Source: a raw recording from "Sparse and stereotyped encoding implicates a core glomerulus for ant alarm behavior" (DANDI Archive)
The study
The authors image odour-evoked calcium signals in the antennal lobe, the brain's first smell centre, of living clonal raider ants (Ooceraea biroi). They ask how alarm pheromones are represented across its glomeruli, and how alike this is between individuals. Each recording tests one odour: an alarm pheromone, a general odorant or paraffin oil (negative control).

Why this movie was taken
It is one recording of the general odorant set: 48% propionic acid, given from 2.3 to 7.3 s to a 60-day-old adult worker (ObirOrco-QF2, 15xQUAS-GCaMP6s, ie1-DsRed). GCaMP6s in olfactory sensory neuron axons brightens as calcium rises. Two-photon imaging of the right antennal lobe; up is lateral, right is anterior, but the picture may be rotated or mirrored. Left: fluorescence, dim planes brightened. Right: largest rise over the first two volumes among the planes, black 0% or less to white +150%; falls are not shown. Both are projections of 8 of 33 planes (35-140 µm deep, 15 µm apart), so depth is lost. Sideways movement was corrected plane by plane; tissue movement or depth drift can still cause speckle, patches or bright edges on the right. 40 volumes, about 1.2 s apart, 0 to 47.18 s; 0.385 µm per pixel. Not chosen for its content; it may be uneventful.

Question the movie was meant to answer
Does calcium in the olfactory sensory neuron axons change around the propionic acid stimulus, and if so where, when and for how long?

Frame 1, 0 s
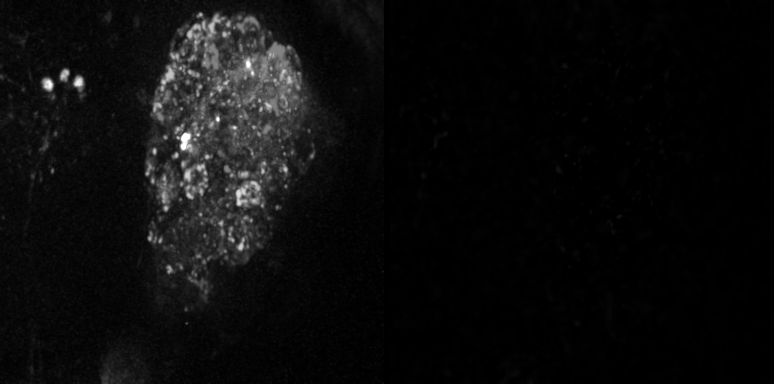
Olfactory sensory neurons in the ant's antenna send axons into the antennal lobe, where, in insects generally, axons sharing a receptor converge on the same glomerulus and synapse onto projection neurons and local interneurons. Clonal raider ants have about 500 glomeruli [PMC11265976], reflecting their many odorant receptors. Because GCaMP6s is driven through Orco, the co-receptor of those receptors, this movie reports calcium in the sensory axons, not in their postsynaptic partners. An odour that excites a receptor should raise firing and calcium entry in its axon terminals, lighting up particular glomeruli.

The test is propionic acid. Insects detect many carboxylic acids through Ir8a-dependent ionotropic receptors [PMC12193925], but in flies Orco and ionotropic co-receptors share many neurons [PMC9020824], and with this reporter in clonal raider ants propionic acid does activate some glomeruli [PMC11265976]. A sparse response is therefore plausible. In that work responses are typically not detected in the first five volumes and are measured over volumes 9 to 14, so a response here may appear only near or after the nominal end of odour.

The lobe is now at rest, 2.3 s before odour. Resting GCaMP6s outlines an elongated lobe of packed glomeruli, some with bright, grainy rims where labelled axons probably concentrate. The brightest puncta, and the three round bodies outside the lobe, may be reporter accumulation or autofluorescence rather than activity. The nearly black change map shows no appreciable rise, as expected because this volume helps define the baseline.

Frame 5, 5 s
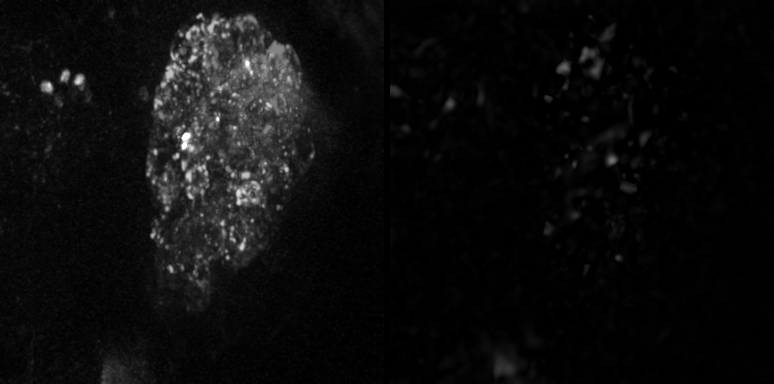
The olfactory sensory axons show no clear response to propionic acid midway through the nominal odour window. Small scattered rises appear from about 2.4 s, but their timing says little: the first two volumes define the baseline, so any noise or motion can first show in the third, and a recording of ethylpyrazine from the same ant steps up equally at that volume. Most of these rises change place from volume to volume, and some lie outside the lobe, where no glomeruli are expected. Over the same seconds the conspicuous anterior ring-shaped glomerulus loses some definition and the round bodies beside the lobe change in brightness and shape. Together these suggest that the brain is shifting slightly in depth, perhaps because the ant moved, bringing different axons into each plane.

Two neighbouring patches near the lobe's lateral end strengthen between 4 and 5 s, one curving around a dark centre. They could be terminals in the rim of one or two glomeruli, but a drifting bright rim would look similar, and a repeat propionic acid recording from this ant shows no rise there during the odour.

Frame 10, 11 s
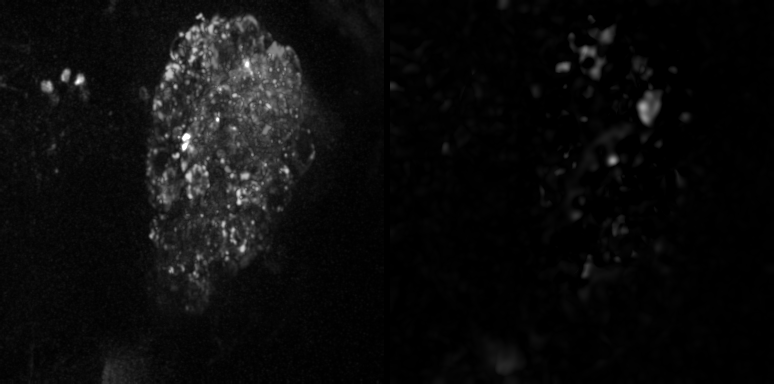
The sensory axons of one anterior glomerulus begin to gain calcium, the first response here that is probably evoked by propionic acid. A compact patch about 10 µm across, roughly glomerulus-sized, is faint at about 8 s, then grows over the next two volumes to nearly half above baseline at 11 s, the strongest rise in the lobe. It stays in place and fills in, while the tissue around it does not brighten. The start just after the nominal odour end does not argue against an odour response: in this preparation responses are typically measured over volumes 9 to 14, about 10 to 16 s here [PMC11265976], and in two other recordings from this ant, one of propionic acid and one of ethylpyrazine, the responding patches likewise begin between 7 and 8 s. Odour travel, lingering vapour and slow GCaMP6s could all contribute to the delay.

Some depth drift is also present, because the anterior ring-shaped glomerulus breaks up by 10 to 11 s. The two lateral patches look less odour-driven: they hold until 7 s, shrink at 8 to 10 s, then return in nearly the same shape without further odour. One small central spot persists from 5 s, ignoring odour offset. There is no lobe-wide response.

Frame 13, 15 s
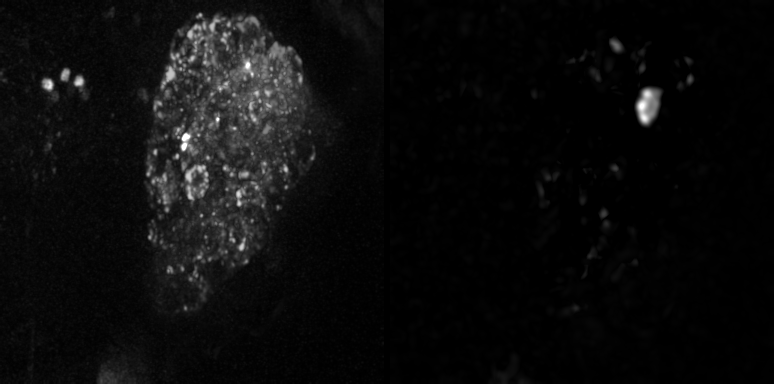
The axons of what is probably one glomerulus in the anterior half of the lobe keep gaining calcium, while the rest of the lobe quiets. The patch that emerged at 8 to 11 s doubles to about 90% above baseline by 15 s, keeping its position and outline as its interior fills in, with the brightest spots along one side, perhaps denser terminals.

The brain has not returned to its resting depth: the anterior ring-shaped glomerulus that was conspicuous at rest stays broken, while a second, more posterior ring sharpens. Even so, drift is a weak explanation for the patch, since it climbs smoothly while the tissue around it does not brighten and the scattered specks thin out. A repeat propionic acid recording from this ant shows a rise of the same size, place and time course. The two lateral patches break up and fade, as expected of motion artefacts, and the central spot only flickers.

The rise still continues more than 7 s after nominal odour offset. GCaMP6s decay would not produce that, so these axons are probably still firing or admitting calcium. Residual odour, slow adaptation or release from presynaptic inhibition could sustain this.

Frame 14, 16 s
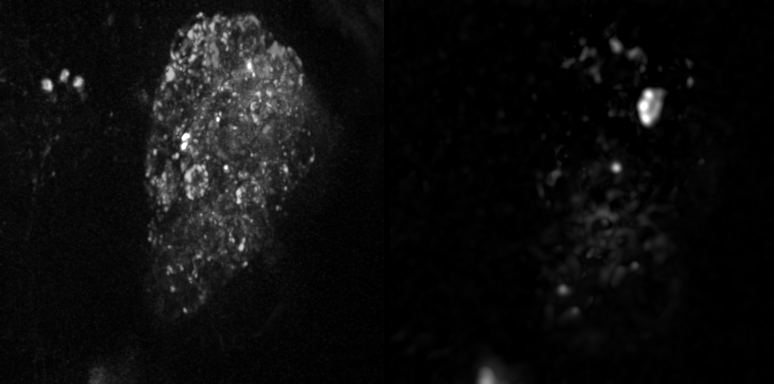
The probable single glomerulus in the anterior half of the lobe is still gaining axonal calcium: its patch has nearly the same outline as at 15 s and rises from about 92% to 102% above baseline, with the spots along its posterior side slightly brighter. The climb is thus slowing but not over, almost 9 s after nominal odour offset.

What is new is a faint, lacy rise across many glomeruli in the medial half of the lobe. Weak, synchronous calcium entry in many axon types could do this, but a brain shift is likelier: in the same volume a rounded outline at the lobe's medial tip fades, and a blurred structure beyond its medial side moves and registers as a strong rise. The central spot brightens again and lateral specks return, as in earlier unstable volumes. If the lacy rise is calcium, it should outlast this movement; if it is displacement, it should vanish when the tissue settles.

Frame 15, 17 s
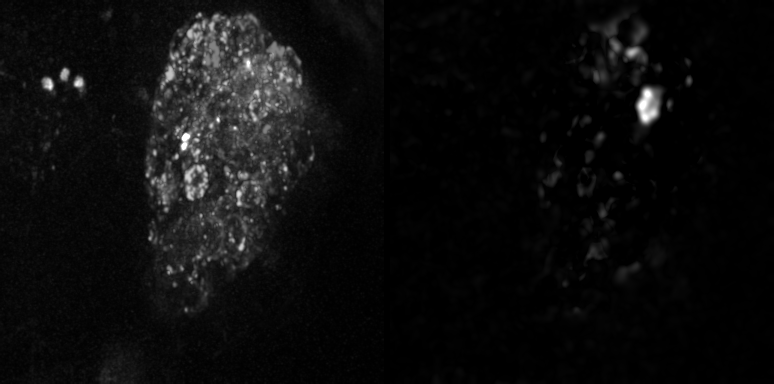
The probable single glomerulus in the anterior half of the lobe gains a little more calcium in its sensory axons, almost 10 s after nominal odour offset. Its patch keeps its place and outline while its anterior-medial corner brightens, so terminals across more of it now show a strong rise, averaging about 110% above baseline. The gain per volume is shrinking, as expected when calcium entry is coming into balance with clearance.

The faint, lacy rise across the medial half has gone within one volume, replaced by sparse specks. Calcium shared by many axon types should fade more gradually with slow GCaMP6s, so this favours the brain shift I suspected. The medial tip's rounded outline also returns, and the rise beyond the lobe disappears. The tissue has not fully settled, though: a thin partial rim now traces the posterior ring-shaped glomerulus, and curved rises reappear near the lateral end, probably from displaced bright edges. The anterior patch persists through both patterns, which strengthens the case for real, local calcium entry, probably driven by the odour.

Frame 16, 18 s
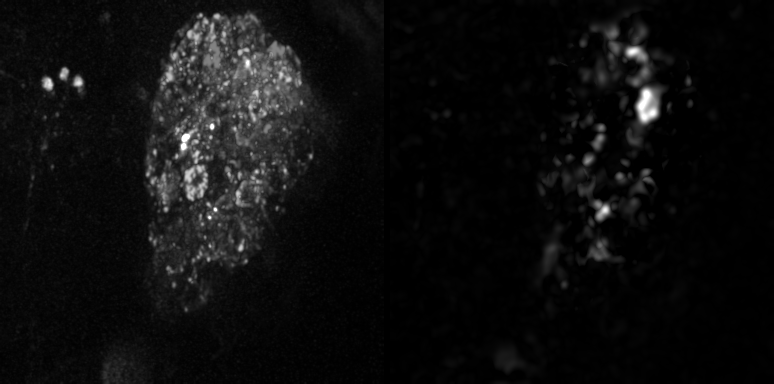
The sensory axons of the probable single anterior glomerulus add a little more calcium, almost 11 s after nominal odour offset. The patch keeps its outline, its mean rise creeps from about 110% to 115%, and its bright spots merge a little along the posterior side. Some of these spots are at the display's ceiling, so the true gain may be larger. The climb is slowing rather than finished, with continued firing or calcium entry still slightly ahead of clearance.

The other rises that spread through the lobe within this one volume look mostly like another brain shift. Two of the clearest, one lateral and one medial to the posterior ring-shaped glomerulus, coincide with compact puncta that newly stand out in the fluorescence. At the same moment a thin fibre appears beyond the lobe's posterior side and the blurred structure past the medial tip brightens, so tissue is probably entering the imaged planes.

The curved rise just lateral to the patch also strengthens. It could be axon terminals in a neighbouring glomerular rim, but similar shapes here have come and gone with movement.

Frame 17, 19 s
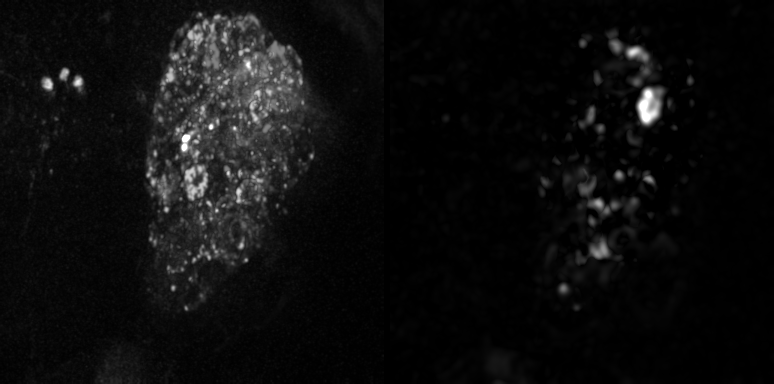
The sensory axons of the probable single anterior glomerulus reach their strongest rise yet, about 120% above baseline and almost 12 s after nominal odour offset. The patch's separate bright spots fuse into a continuous band along its posterior and medial sides, while its anterior interior stays weaker. About a quarter of the patch, mostly in that band, is now at the display's +150% ceiling, so further gains there would be hidden. Terminals are probably still firing or admitting calcium, perhaps more strongly on one side of the glomerulus.

Elsewhere the tissue is still displaced. Of the rises tied to puncta around the posterior ring-shaped glomerulus, one lateral spot vanishes within one volume, too fast for GCaMP6s decay alone, another keeps its bright punctum, and the medial one weakens; the fibre beyond the lobe fades. Faint ring outlines become clearer in the medial half, probably glomerular rims entering focus.

The curved rise lateral to the patch survives this reshuffling but does not grow, so movement remains at least as good an explanation as calcium.

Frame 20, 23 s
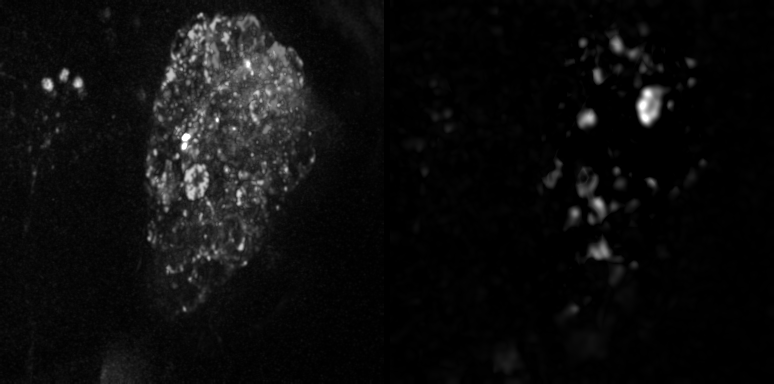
The sensory axons of the probable single anterior glomerulus have stopped gaining calcium and begun to lose it, almost 16 s after nominal odour offset. Their patch keeps its outline, but its mean rise slips from about 120% at 19 s to 105%, and the saturated band loosens back into separate bright spots. Calcium entry is probably no longer keeping up with clearance.

A second candidate appears in the posterior half, roughly level with this patch. A faint, elongated spot at 19 s fills into a compact, rounded rise by 22 s and holds at 23 s. These could be terminals of another glomerulus. In a repeat propionic acid recording from this ant a patch rises at the same site, from about 12 s, whereas ethylpyrazine leaves the site dark, so a slow, weaker odour response is credible. Its different start time in the two recordings leaves room for movement bringing the glomerulus into an imaged plane.

The brain probably shifts again at 23 s: a lacy medial rise that was strong at 21 to 22 s weakens sharply within one volume, while the posterior ring-shaped glomerulus stays sharp and the medial tip changes. The curved rise lateral to the anterior patch breaks up at the same moment, which points to movement rather than calcium.

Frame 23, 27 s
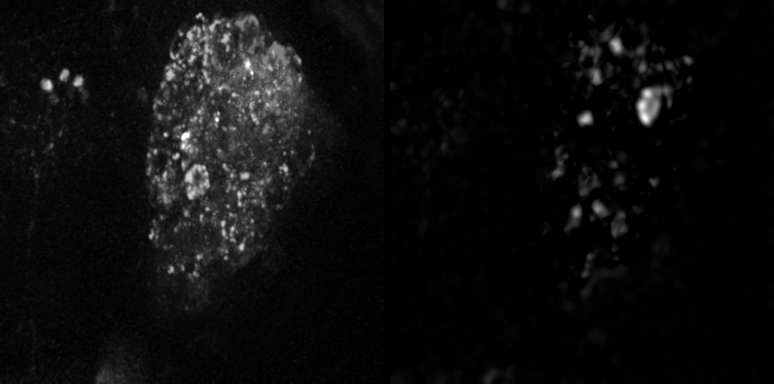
The sensory axons of the probable single anterior glomerulus still hold high calcium, almost 20 s after nominal odour offset, but the level is falling. Their patch keeps its outline and bright posterior spots while its mean rise drops from about 105% at 23 s to 87% at 27 s, the largest step coming in the last volume, when the brain also shifts. Had calcium entry stopped at 23 s, even slow GCaMP6s should have fallen further by now, so some firing or calcium entry probably continues. In flies, calcium in sensory axons can likewise outlast an odour [PMC5960692].

The posterior candidate holds its place and strength through 25 s, then shrinks to a smaller, squarer core at 27 s. It loses area just as the brain shifts: the medial tip loses definition and lacy specks spread through the lateral lobe. The shrinkage may therefore be displacement rather than a loss of calcium.

A new hooked rise beside the anterior patch also appears in that volume, so it is more likely a displaced rim than recruitment of a neighbouring glomerulus.

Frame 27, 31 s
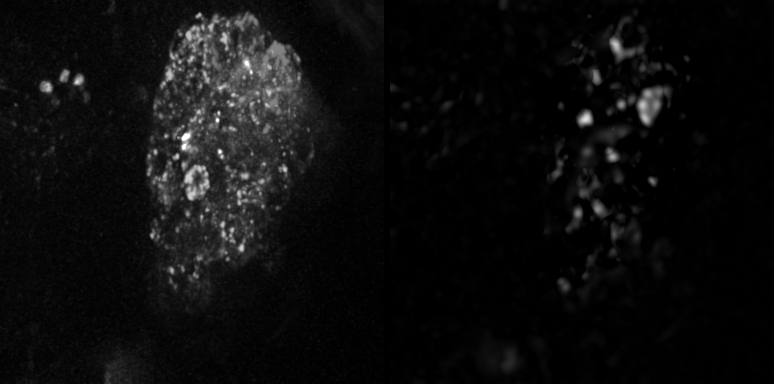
The sensory axons of the probable single anterior glomerulus continue to lose calcium, though slowly: almost 24 s after nominal odour offset their patch keeps its outline while its mean rise falls from about 87% to 67%, just over half its peak. So gradual a loss suggests that some calcium entry still partly offsets clearance.

A faint, smooth band emerges in the central lobe between this patch and the posterior ring-shaped glomerulus at 28 s and strengthens gradually to 31 s, alongside a small spot that soon doubles. Weak calcium entry into neighbouring axons could do this, but so could tissue creeping slowly in depth. It starts far later than the anterior patch.

Most other rises barely change between 28 and 30 s, including the posterior candidate's core and the hooked rise. A compact spot near the lateral end is now among the strongest in the lobe. It appeared in one step at 15 s and stepped up again with the shift at 27 s, and ethylpyrazine recordings from this ant show a spot there too, so displacement is likelier than an odour response. The brain may have settled slightly away from its resting position, where a displaced rim would also look steady.

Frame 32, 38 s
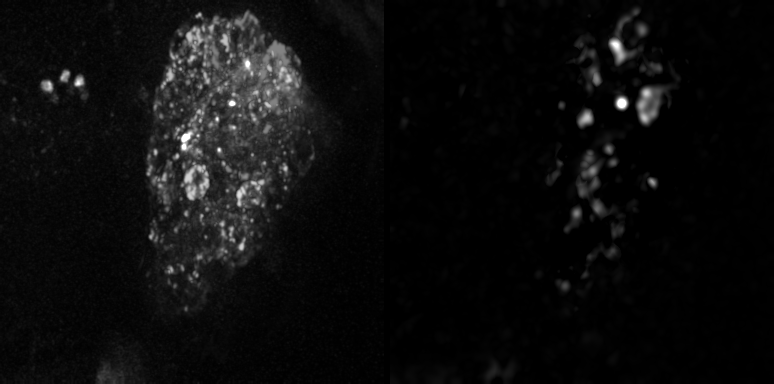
The sensory axons of the probable single anterior glomerulus still hold raised calcium almost 31 s after nominal odour offset. Their patch keeps its outline and stays near 66 to 73% above baseline from 33 to 38 s, so the decline has almost paused.

Over the same volumes the anterior ring-shaped glomerulus, sharp at rest and broken since about 10 s, regains much of its outline and keeps it, without a matching rise over it. That part of the brain has therefore moved back toward its resting depth, yet the patch stays raised, which favours lasting calcium over lasting displacement. The central band fades from 34 s and has almost gone by 38 s, as expected if it came from drift.

The strongest new rise is a compact, round spot between this patch and the posterior candidate. It jumps from about a third above baseline to saturation within one volume at 33 s, then stays almost unchanged as a matching punctum stands out in the fluorescence. Calcium entry into a small group of terminals could do this, but a bright punctum moving into an imaged plane fits the step and constant shape better, and the repeat propionic acid recording shows no such spot. The posterior candidate holds, dimming only a little.

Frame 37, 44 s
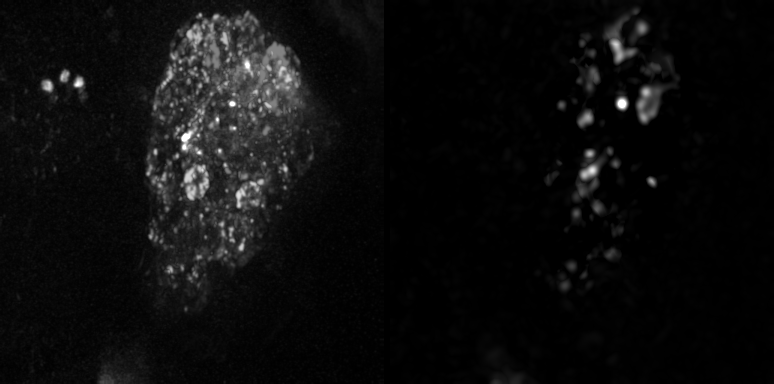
The sensory axons of the probable single anterior glomerulus still hold raised calcium 36 s after nominal odour offset. Their patch keeps its place and outline but weakens from about 66% above baseline at 38 s to about 50% at 44 s, most of it in one step at 39 s. Residual firing or calcium entry probably still offsets some of the clearance.

A local rise strengthens over the lateral part of the posterior ring-shaped glomerulus, where blurred spots sharpen into a bright pair by 42 s and then hold. Calcium entry into a subset of its terminals could do this. Slight displacement of its bright, grainy rim is at least as likely, since only part of the ring brightens, its rim has looked sharper than at rest since about 16 s, and the repeat propionic acid recording from this ant shows no sustained rise there.

The compact spot posterior to the anterior patch dims sharply at 39 s, then returns to saturation in the next volume with the same shape. That brief loss and full recovery supports a punctum moving out of and back into an imaged plane, and the patch's own step at 39 s may partly be the same shift. No renewed lobe-wide response appears.

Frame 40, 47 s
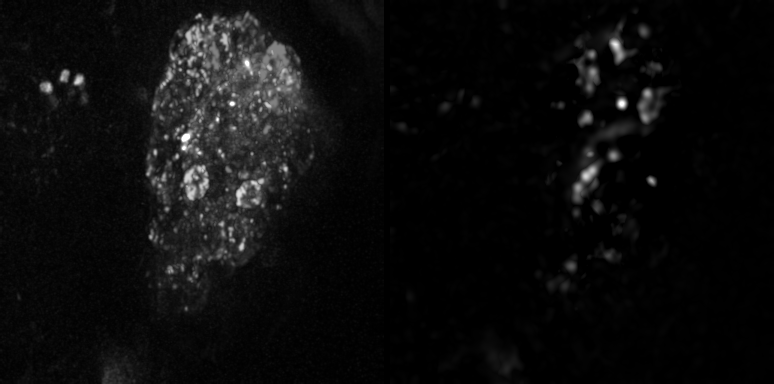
The sensory axons of the probable single anterior glomerulus end the recording with raised calcium, 40 s after nominal odour offset. Their patch slips from about 50% above baseline at 44 s to 41% at 47 s, a third of its peak, so the slow decline continues without reaching baseline.

A smooth band reappears at 46 s between this patch and the posterior ring-shaped glomerulus, and strengthens by 47 s, much like the one at 28 to 31 s. Specks arise beyond the lobe's posterior side in the same volumes, where no glomeruli are expected, so the brain has probably shifted back to a similar depth. The rise over the posterior ring spreads along its posterior side, consistent with its rim being displaced.

Across the movie, the axons show no lobe-wide response to propionic acid. The anterior patch is probably a sparse, odour-evoked response: it started with the delay usual in this preparation, rose smoothly while its surroundings did not brighten, stayed raised when a neighbouring ring returned to focus, and has a match in a second propionic acid recording from the same ant. The smaller posterior patch, also matched there, is a less certain second response. Why the calcium lasts so long is not shown.

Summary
Sensory neurons in the antenna send axons into the antennal lobe, where those sharing a receptor are expected to converge on one glomerulus. An odour that excites them should raise calcium in their terminals and brighten GCaMP6s there. At 0 s the axons were at rest. During the nominal propionic acid window (2.3 to 7.3 s) they showed only small, scattered rises, including two lateral patches that later faded, returned and broke up like motion artefacts.

From about 8 s one anterior patch, about 10 µm across and so roughly one glomerulus, gained calcium smoothly. It reached half its maximum at about 12 s and peaked near 19 s at about 120% above baseline, partly at the display ceiling, then declined to about 67% at 31 s and 41% at 47 s. A smaller posterior patch rose from about 19 s and was still raised at the end. A second propionic acid recording from the same ant shows both patches at the same sites, so these are probably odour responses, the posterior one less surely. Most other rises coincided with glomeruli and puncta entering or leaving focus, so brain movement probably explains most of them.

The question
Yes, probably, but only in very few axons. Within the planes shown, propionic acid is followed by a sparse rise in one anterior glomerulus, detectable from about 8 s, maximal near 19 s, above half its peak until about 38 s and still present at 47 s, at least 39 s in all. A second, posterior glomerulus probably joins from about 19 s. There is no lobe-wide rise; falls were not displayed, so inhibition cannot be judged. The start about 1 s after the nominal odour end fits this preparation: in published work on this ant line responses are typically not detected in the first five volumes and are measured over volumes 9 to 14 [PMC11265976], and an ethylpyrazine recording from this ant starts equally late. Ethylpyrazine drives a mostly separate patch centred about 6 µm away, so the site depends on the odour. Movement does not easily explain the anterior patch, because surrounding tissue did not brighten with it and it stayed raised after a neighbouring ring-shaped glomerulus returned toward its resting focus. No paraffin oil recording was compared, so the link to the odour is probable rather than proven.

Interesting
1. The anterior glomerulus stays raised for tens of seconds after a 5 s odour. Lingering vapour, continued firing or slow calcium clearance could each do this; in flies, calcium in sensory axons can also outlast an odour [PMC5960692]. I have moderate to high confidence in the calcium rise and low confidence in its cause. Measure vapour at the antenna, record sensory firing, and repeat with paraffin oil and weaker doses.

2. A concentrated acid excites very few Orco-reporter axons. Insects detect many carboxylic acids through Ir8a-dependent ionotropic receptors [PMC12193925], which may lie mainly outside the labelled neurons, but in flies Orco neurons also express ionotropic co-receptors [PMC9020824]. The responding axons could therefore use either receptor family. Confidence is low. Silence Orco or Ir8a, and express GCaMP in ionotropic-receptor neurons.

3. Some glomeruli have bright, grainy rims and dark centres (rings at 0 and 47 s). Sensory terminals may occupy an outer zone, as reported for axons of one sensillum type in honeybees [PMC4148592], leaving the core to other neurites. Confidence is moderate for rim enrichment, low for its function. Co-label sensory axons, projection neurons and synapses in fixed brains.

